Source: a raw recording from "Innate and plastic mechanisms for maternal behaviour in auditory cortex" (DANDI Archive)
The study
Mouse pups away from the nest emit ultrasonic distress calls, and virgin females can learn to retrieve them while co-housed with a mother and litter. The authors imaged calcium in excitatory or inhibitory neurons of female auditory cortex during tones, pup calls and morphed calls, asking how much sensitivity to calls is innate and how experience and oxytocin shape it.

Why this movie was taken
It is one of many recordings made at baseline, first retrieval and 24 h later to follow cortical responses; it was not chosen for what it shows. Virgin C57BL/6 female NV41, 24 h after first retrieving pups, in vivo. One grey panel: two-photon imaging of a calcium indicator (type not stated) in inhibitory neurons; brighter means more calcium, which rises with firing. Pup calls morphed in tempo (changed interval between syllables) were played; the session name suggests call 61f, listed as a prototype. Sound times are not stored. Raw rate 3.9 frames/s; the clip is a 58 s excerpt (0 to 58.11 s) from mid-session. A 7-frame (1.8 s) running mean and 1.3 px smoothing blur fast events. Fine flicker is photon noise. Contrast is fixed; motion and bleaching are uncorrected. Scale unknown; the picture may be rotated or mirrored.

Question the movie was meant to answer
Do inhibitory neurons in auditory cortex change brightness while morphed pup calls are played, and if so which cells and when?

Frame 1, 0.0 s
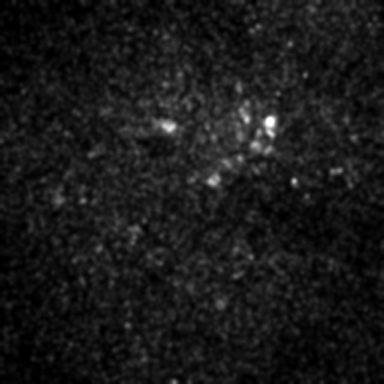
Inhibitory neurons of a virgin female's auditory cortex are being filmed through their calcium. In cortex generally, these GABA-releasing cells are a minority, roughly a fifth or less of neurons; excited by thalamic and local inputs, they limit how strongly and for how long excitatory neighbours fire. Each spike opens voltage-gated calcium channels, calcium binds the indicator and the cell brightens, then dims over about a second or more as calcium is pumped out. Pup calls morphed in tempo test whether this inhibition depends on the interval between syllables, here one day after the female first retrieved pups, when experience and oxytocin may have adjusted it.

At this moment the network looks mostly quiet, with signal confined to a few structures. One compact, probable cell body is brightest, with smaller spots clustered beside it that could be dendrites, boutons or parts of other cells. An elongated cell, tapering on one side as if into a process, and a lobed body farther off are moderately bright, while most of the field stays near background. A single frame cannot separate recent firing from high resting calcium or heavy indicator expression; only brightening and decay over time can, and without sound times a rise cannot be assigned to a call.

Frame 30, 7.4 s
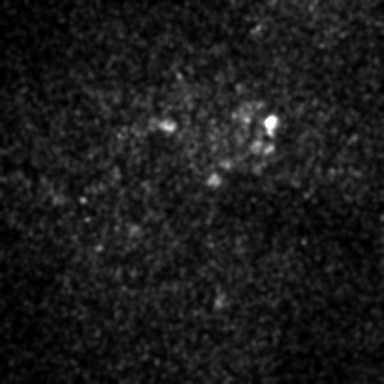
One inhibitory neuron, the brightest cell, probably changes its firing. Its cell body loses about half its signal by 1.3 s, brightens through 2.6 and 3.6 s, and stays high from about 4 to 7.4 s. The dimming fits calcium being pumped out after earlier spikes. The climb and plateau then suggest repeated or sustained firing, since a single brief burst would probably have faded by 7.4 s, even allowing for the averaging. This fluctuation means its brightness at the start was not just heavy indicator expression.

The elongated cell holds roughly constant and the farther, lobed cell rises only slightly near 4.5 s, which argues against a field-wide change in light or a strong shared response. The fainter cell body nearest the brightest one, however, dims by almost a third and recovers alongside it in the first three seconds. The two may share some input, or a small focus shift may affect both, because the streak-like structure beside them is sharp around the dip and more diffuse after 2.6 s. Pup calls might drive these cells, but so might spontaneous activity or arousal.

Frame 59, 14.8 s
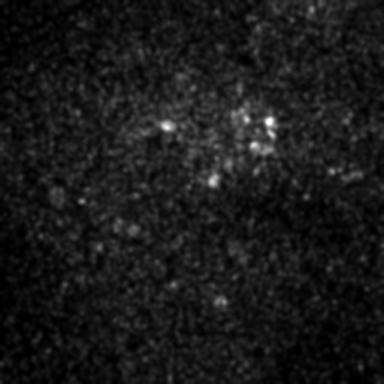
The brightest inhibitory neuron probably ends its bout of firing. Its cell body stays high at 8.7 s, then falls by about 40% by 10.0 s and stays low to 11.3 s, as expected when spiking slows and calcium is pumped out faster than it enters. It recovers only partly around 12 to 13.3 s, which may be a weaker bout, fades to a new low near 14 s, and is rising again at 14.8 s. Together with the earlier dip and climb, this looks like activity waxing and waning over seconds; without sound times it cannot be matched to calls.

The small structure beside it remains bright while the cell body fades. It may therefore belong to another cell, or be a process with its own calcium level. Focus drift is a rival explanation, since this structure sharpens and the elongated cell's process shows clearly around 12 to 13.6 s, then fades. The elongated cell and the fainter body nearest the brightest one also dim, by a quarter to a third between about 9.5 and 11 s, so part of the decline may be shared drive ending or movement. The farther, lobed cell falls much less, so a uniform network decline is unlikely.

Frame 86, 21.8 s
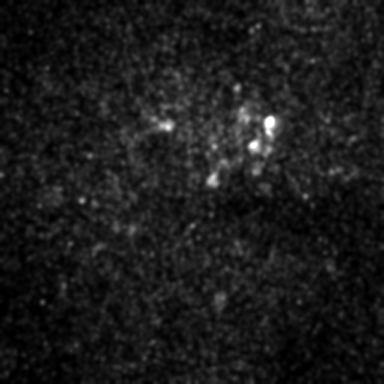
Three inhibitory neurons now probably fire in partly separate bouts. The brightest cell is strong at 15.9 and 17.2 s, falls sharply by 18.4 s, stays low through 20.5 s and is bright again at 21.8 s. The farther, lobed cell rises with its first bout, peaking about two-thirds above its earlier level near 16.9 s, and is still raised at 20.5 s when the brightest cell has dimmed. Shared drive could start both, but they do not end together.

A second cell body close to the brightest one is faint at 18.4 s, then brightens at 19.5 s and is strongest around 20.5 to 21 s while the first is low or only beginning to rise. This offset suggests partly separate inputs; mutual inhibition is possible, but both are bright at 21.8 s, and the movie cannot test it.

The small structure beside the first cell stays bright through that cell's low phase, which weakens focus loss as the explanation and favours a separate source. Some movement remains possible. Calls or spontaneous activity could produce these bouts.

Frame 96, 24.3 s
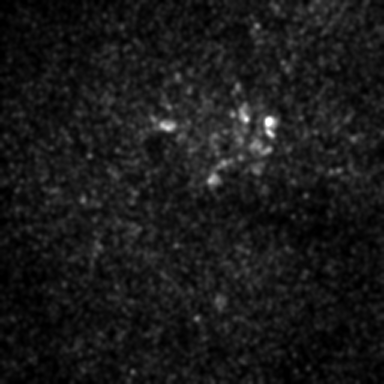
The second inhibitory neuron probably stops or slows its firing while the brightest cell's bout continues. The second cell fades steadily from 21.8 s and is diffuse and dim by 23.6 s, a decline over about two seconds that fits calcium being pumped out with few new spikes. The brightest cell is strongest around 22.3 to 23.0 s and only begins to shrink and dim by 24.3 s. Their peaks are again offset, with the second cell leading, so they probably have partly separate inputs even though their bouts overlap.

Some of the second cell's loss may come from tissue movement. As it fades, it changes from compact to patchy, a nearby elongated structure sharpens, and a thin beaded process emerging from a cell farther off becomes clearer. These changes in shape suggest a slightly different depth rather than calcium entry alone. Other bright cells hold fairly steady, arguing against a shared network response, and neither cell's bout can be tied to a pup call.

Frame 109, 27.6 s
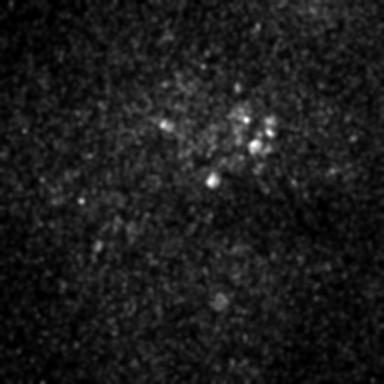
The brightest inhibitory neuron probably ends its bout, and activity appears to pass to the second cell. The first cell's body dims steeply from 24.3 to 25.3 s and stays low through 27.6 s. The small structure beside it, the streak-like structure nearby and the farther cell's beaded process all remain clear during that fall. This argues against a general loss of focus and favours calcium clearance after spiking slows, although a process becoming clear can itself mean a slightly different depth.

The second cell brightens by 26.1 s and is strong from 26.6 s, about a second after the first has faded. The alternation seen earlier thus recurs, which suggests partly separate inputs.

The second rise is less certain, because tissue depth probably shifts between 25.3 and 26.1 s: the beaded process fades, the second cell becomes compact again and the streak-like structure turns patchy. The farther cell also brightens, most clearly by 27.6 s. Because this continues after the process has faded, renewed firing may contribute, but further drift could too. Neither rise can be assigned to a call.

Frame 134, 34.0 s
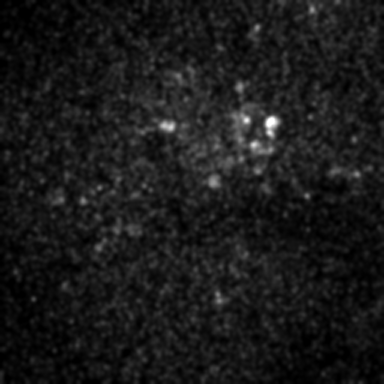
Several inhibitory neurons probably fire in overlapping bouts, then quieten as the brightest cell starts a new one. The farther cell stays high from 27.6 s, peaks around 29.7 to 30.7 s, then fades to a dim round body by 34.0 s. It keeps its outline and place while dimming, so calcium clearance after spiking slows is likelier than focus loss, and renewed firing, tentative in my last note, gains support.

The second cell dips at 28.7 s while the farther cell stays bright, so their inputs are probably partly separate. Yet it peaks at 30.7 s together with the farther cell and the elongated cell, and all three are weaker by 33.0 s. That suggests some shared drive, perhaps a call or arousal, although the elongated cell's change into two lobes allows some depth shift.

The brightest cell stays low through the shared peak and rises sharply only between 33.0 and 34.0 s, which argues against one field-wide cause.

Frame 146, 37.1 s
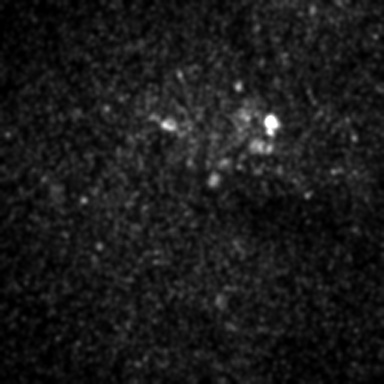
The brightest inhibitory neuron probably fires through a sustained bout. Its cell body grows brighter and broader from 34.0 to 35.1 s, then stays high through 37.1 s. A single short burst would probably have begun to fade by then, so continued calcium entry is likelier. The core looks saturated, so smaller changes in firing during the plateau could be hidden.

The second cell had already dimmed before this bout began and now changes little, losing its compact outline and becoming a dim patch. It therefore gives no new evidence for alternation.

The elongated cell has its strongest rise so far, about 40% above its 34.0 s level around 36 s, and the farther cell recovers slightly with it. Renewed firing in both is possible, but the tissue probably shifts depth: from about 35.6 s a faint process appears near the farther cell, the streak-like structure divides into patches, and by 37.1 s fine processes appear around the elongated cell, whose body now has a darker centre. None of these changes can be tied to a call.

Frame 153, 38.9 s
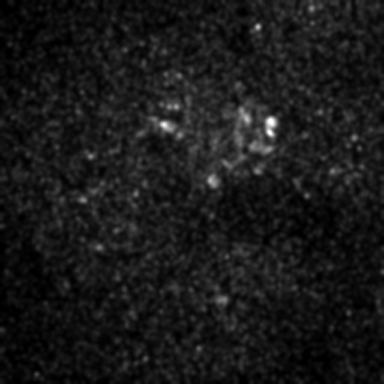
The brightest inhibitory neuron either begins to leave its bout or shifts slightly out of the imaged depth. Its cell body dims gradually from about 37.6 s and faster after 38.7 s, as calcium clearance could produce, while the small structure beside it is clearest near 38 s and the two nearly match by 38.9 s. The second cell dims by about 30% over the same interval, so a cause common to both neighbours, such as movement or ending of shared drive, is plausible.

Over the same interval the streak-like structure lengthens, a bent process sharpens near the farther cell, and a row of beads appears beside the elongated cell. The beads are probably varicosities on a dendrite or axon. Firing would not readily reveal so many processes together while two neighbouring round bodies fade, so tissue movement probably contributes. No call response can be identified.

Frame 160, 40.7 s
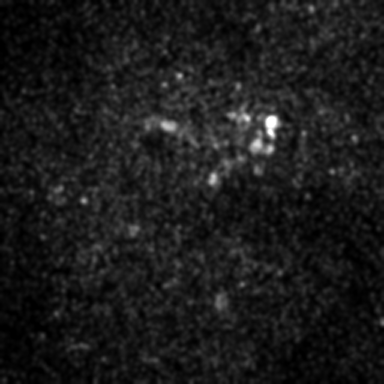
The brightest inhibitory neuron either resumes stronger firing or returns toward its earlier focal depth, and these frames cannot cleanly separate the two. Its cell body reaches a low near 39.4 s, at roughly 60% of its plateau, then brightens and broadens from about 40.2 to 40.7 s. The row of beads beside the elongated cell disappears over this interval, while the farther cell's bent process breaks into diffuse patches and a different faint process appears beyond the elongated cell. Such replacement of processes points to tissue movement, so the dip may have been partly a focus change rather than the end of a bout.

The second cell rises with it, brightening by more than half between 39.4 and 40.7 s as it and the small lobe beside it become compact. Shared input, such as a call or arousal, could explain this, but so could movement. The streak-like structure becomes a branching patch without a clear rise, and the elongated and farther cells brighten only slightly, so a network-wide increase in inhibition is unlikely.

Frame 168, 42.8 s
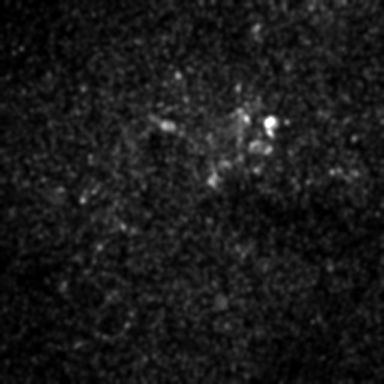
The brightest inhibitory neuron probably keeps its calcium high through continued firing. Its cell body holds a near-constant, saturated core from 40.7 to about 42.2 s and has slipped by only about a tenth at 42.8 s, longer than one brief burst would readily explain.

The second cell parts company with it, peaking near 41.2 s, then losing about 40% by 42.8 s and leaving a ring with a darker centre. Many calcium indicators are kept out of the nucleus [PMC8060029], so the ring is probably this cell's cytoplasm around its nucleus. Calcium clearance could contribute to its fading, but a new imaging depth is at least as likely: by 42.5 to 42.8 s the streak-like structure lengthens, the elongated cell's process sharpens on one side while the other fades, and the farther cell becomes dimmer and angular.

This divergence weakens the shared input suggested for the rise near 40.7 s. No call response can be identified.

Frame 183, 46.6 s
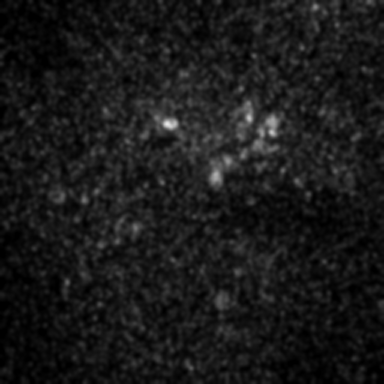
The brightest inhibitory neuron probably ends its long bout, because its cell body collapses from a saturated core at 42.8 s to a dim patch by 43.5 s and reaches one of its lowest levels near 44.5 s. The nearby cells keep their outlines during this fall, and the small structure beside it stays bright, so slowed spiking and calcium clearance explain it better than focus loss. Saturation probably hid the start of the decline.

As it dims, the second cell, the farther cell and the elongated cell all brighten by roughly a third to a half, strongest around 44.0 to 44.6 s. Shared excitation, or release from the first neuron's inhibition, could produce this, but neither can be tested here.

From 45.3 s the tissue shifts sideways and probably in depth: the farther cell lengthens, the second cell breaks up, the elongated cell loses its tapering process, and faint ring-shaped cells emerge elsewhere. The first neuron's partial recovery by 46.1 s, and the other cells' fading, are therefore ambiguous. No change can be matched to a call.

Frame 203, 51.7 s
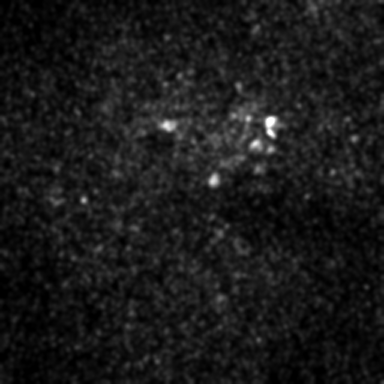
The brightest inhibitory neuron probably enters a new bout of firing, although a return toward an earlier imaging depth may exaggerate it. Its dim, patchy cell body becomes compact by 48.4 to 49.2 s, then brightens progressively to 51.7 s, still below its earlier plateaus. A climb this slow, lasting about four seconds, fits repeated spikes adding calcium faster than it is cleared, but also tissue moving back. The small structure beside it fades to its faintest near 48 s, when the tissue is most displaced, and brightens as the tissue returns, so their parallel rise is weak evidence that it is a process of this cell.

The second cell is at its faintest near 50 s and emerges as a compact bright spot only around 50.9 to 51.7 s, while the first is still rising. They may now share some drive, so strict alternation does not hold.

Tissue movement clearly contributes: the elongated cell smears into a streak around 48.4 s and then regains a compact body, the farther cell rounds up and brightens, and the faint ring-shaped cells fade. The streak-like structure breaks into small points, so brightening is not field-wide. No call response can be identified.

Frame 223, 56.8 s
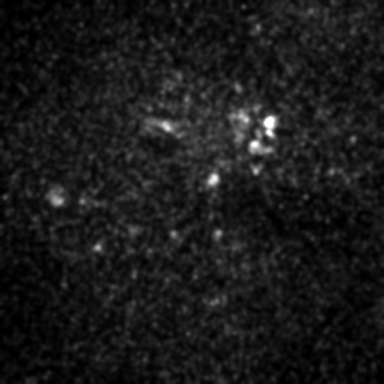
The brightest inhibitory neuron probably keeps firing while its neighbour, the second cell, falls and then starts a new bout. The first cell's body stays high throughout with a saturated core, though narrower than in its earlier plateaus, so calcium entry probably continues and smaller changes in firing could be hidden. The second cell becomes diffuse and dim by 53.5 to 54.3 s, is compact again at 55.0 s, roughly doubles to a peak around 56.1 s and eases slightly by 56.8 s. A slow fall and faster return fit calcium clearance followed by renewed spiking, and the overlap with the first cell's plateau further weakens alternation or simple mutual inhibition.

Depth change remains a serious rival for the second cell's rise. From about 55 s a V-shaped structure beside it sharpens, the elongated cell thins into a streak with processes, and a distant round cell and several small spots emerge. The farther cell holds fairly steady and the streak-like structure turns patchy, so there is no sign of a network-wide rise in inhibition. No call response can be identified.

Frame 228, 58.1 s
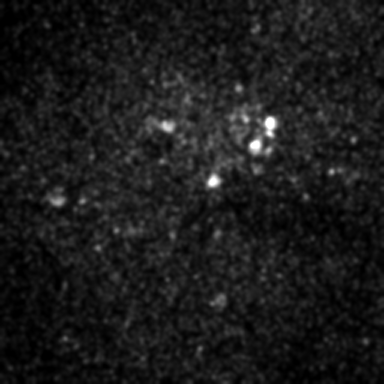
The second inhibitory neuron probably fires more strongly, joining the brightest cell in an overlapping bout, while the farther cell rises with it. The second cell's body becomes rounder and gains about a third, approaching saturation, between about 57.6 and 58.1 s, and the brightest cell stays saturated at its core, so both probably still have calcium entering faster than it is cleared. The farther cell gains about a quarter from 56.8 s, mostly in the last half second, and nearly regains its level of around 30 s. The joint jump of the second and farther cells suggests shared drive from a call, arousal or spontaneous activity, or a movement affecting both.

Tissue depth is also changing: the V-shaped structure and small spots fade, the distant round cell dims, and the elongated cell turns from a streak into a compact body. The second cell strengthens as the V fades, although the two had appeared together earlier, so one focus change is less likely to explain both its rises.

Over the clip, then, a few inhibitory neurons wax and wane over seconds, sometimes together, but none can be shown to respond to calls without sound times.

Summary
Inhibitory neurons release GABA onto neighbouring cells and limit how strongly and how long they fire. Spiking lets calcium in, and the indicator brightens until pumps clear it.

Here a few cells waxed and waned over seconds while most of the field stayed dim. The brightest neuron dipped near 1.3 s, stayed high from about 4 to 8.7 s, fell by 10.0 s, recovered partly near 12 to 13 s, dipped again near 14 s, and was bright at 15.9–17.2 and 21.8–24.3 s. After a long low phase it stayed high from 34.0 to 42.8 s with an ambiguous dip near 39.4 s, collapsed by 43.5 s, and climbed slowly from about 48 s to a lower plateau that lasted to the end. A second cell brightened near 19.5–22, 26–28, 29.5–32 and 55–58.1 s, with smaller rises near 41, 44 and 52 s, sometimes while the first was dim and sometimes with it. A farther cell peaked near 17 and 30 s and rose again at 58.1 s. The elongated cell changed less, brightening near 31 and 36 s. Depth shifts, shown by processes appearing and vanishing and strongest from about 45 to 51 s, probably exaggerated some of these changes.

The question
The movie answers it partly. Inhibitory neurons do change brightness, most convincingly the brightest one: its body is saturated at 37.1 s, dim and patchy at 46.6 s, and saturated at its core at 58.1 s. Its fall from 42.8 to 43.5 s, while nearby outlines held, is the best evidence for a real calcium change, and tissue well away from it does not predict its rises and falls better than chance. The second and farther cells also change, but they are less certain, because both tend to brighten as the tissue moves slightly sideways (correlation about 0.5), and the farther cell can be partly predicted from the rest of the field. Whether calls caused any of this is not answered at all: sound times are missing, so evoked and spontaneous activity look alike, and one tempo cannot be compared with another.

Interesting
1. The brightest neuron stays high for many seconds (34.0–42.8 s, if its dip near 39 s was movement, and the final plateau). In another recording of the same field in this mouse it stays high for about 11 s. This could reflect arousal or running rather than single calls; in mouse auditory cortex, running onset raises activity in some somatostatin and other neurons and lowers it in others [PMC10216262]. Confidence is moderate for prolonged activity and low for its cause. Pupil and running records, sound times and subtype labels would test it.

2. The second and farther cells rise and fall together more than expected by chance (correlation about 0.55), while neither is clearly correlated with the brightest cell. They could share a drive that the brightest cell lacks, or share a response to movement. Confidence is low to moderate because movement can mimic this. Motion-corrected correlations, with a calcium-insensitive marker, would test it; paired recordings could test direct coupling.

3. The small structure beside the brightest cell often stays bright when that cell body dims, including near 10–11, 20 and 44 s, while its fading and return between 46 and 52 s follow tissue movement. It could be another cell's process, or a dendrite with its own calcium. Confidence is low. A depth stack and sparse labelling would show whether they connect, and fast multi-plane imaging would show whether their signals are independent.

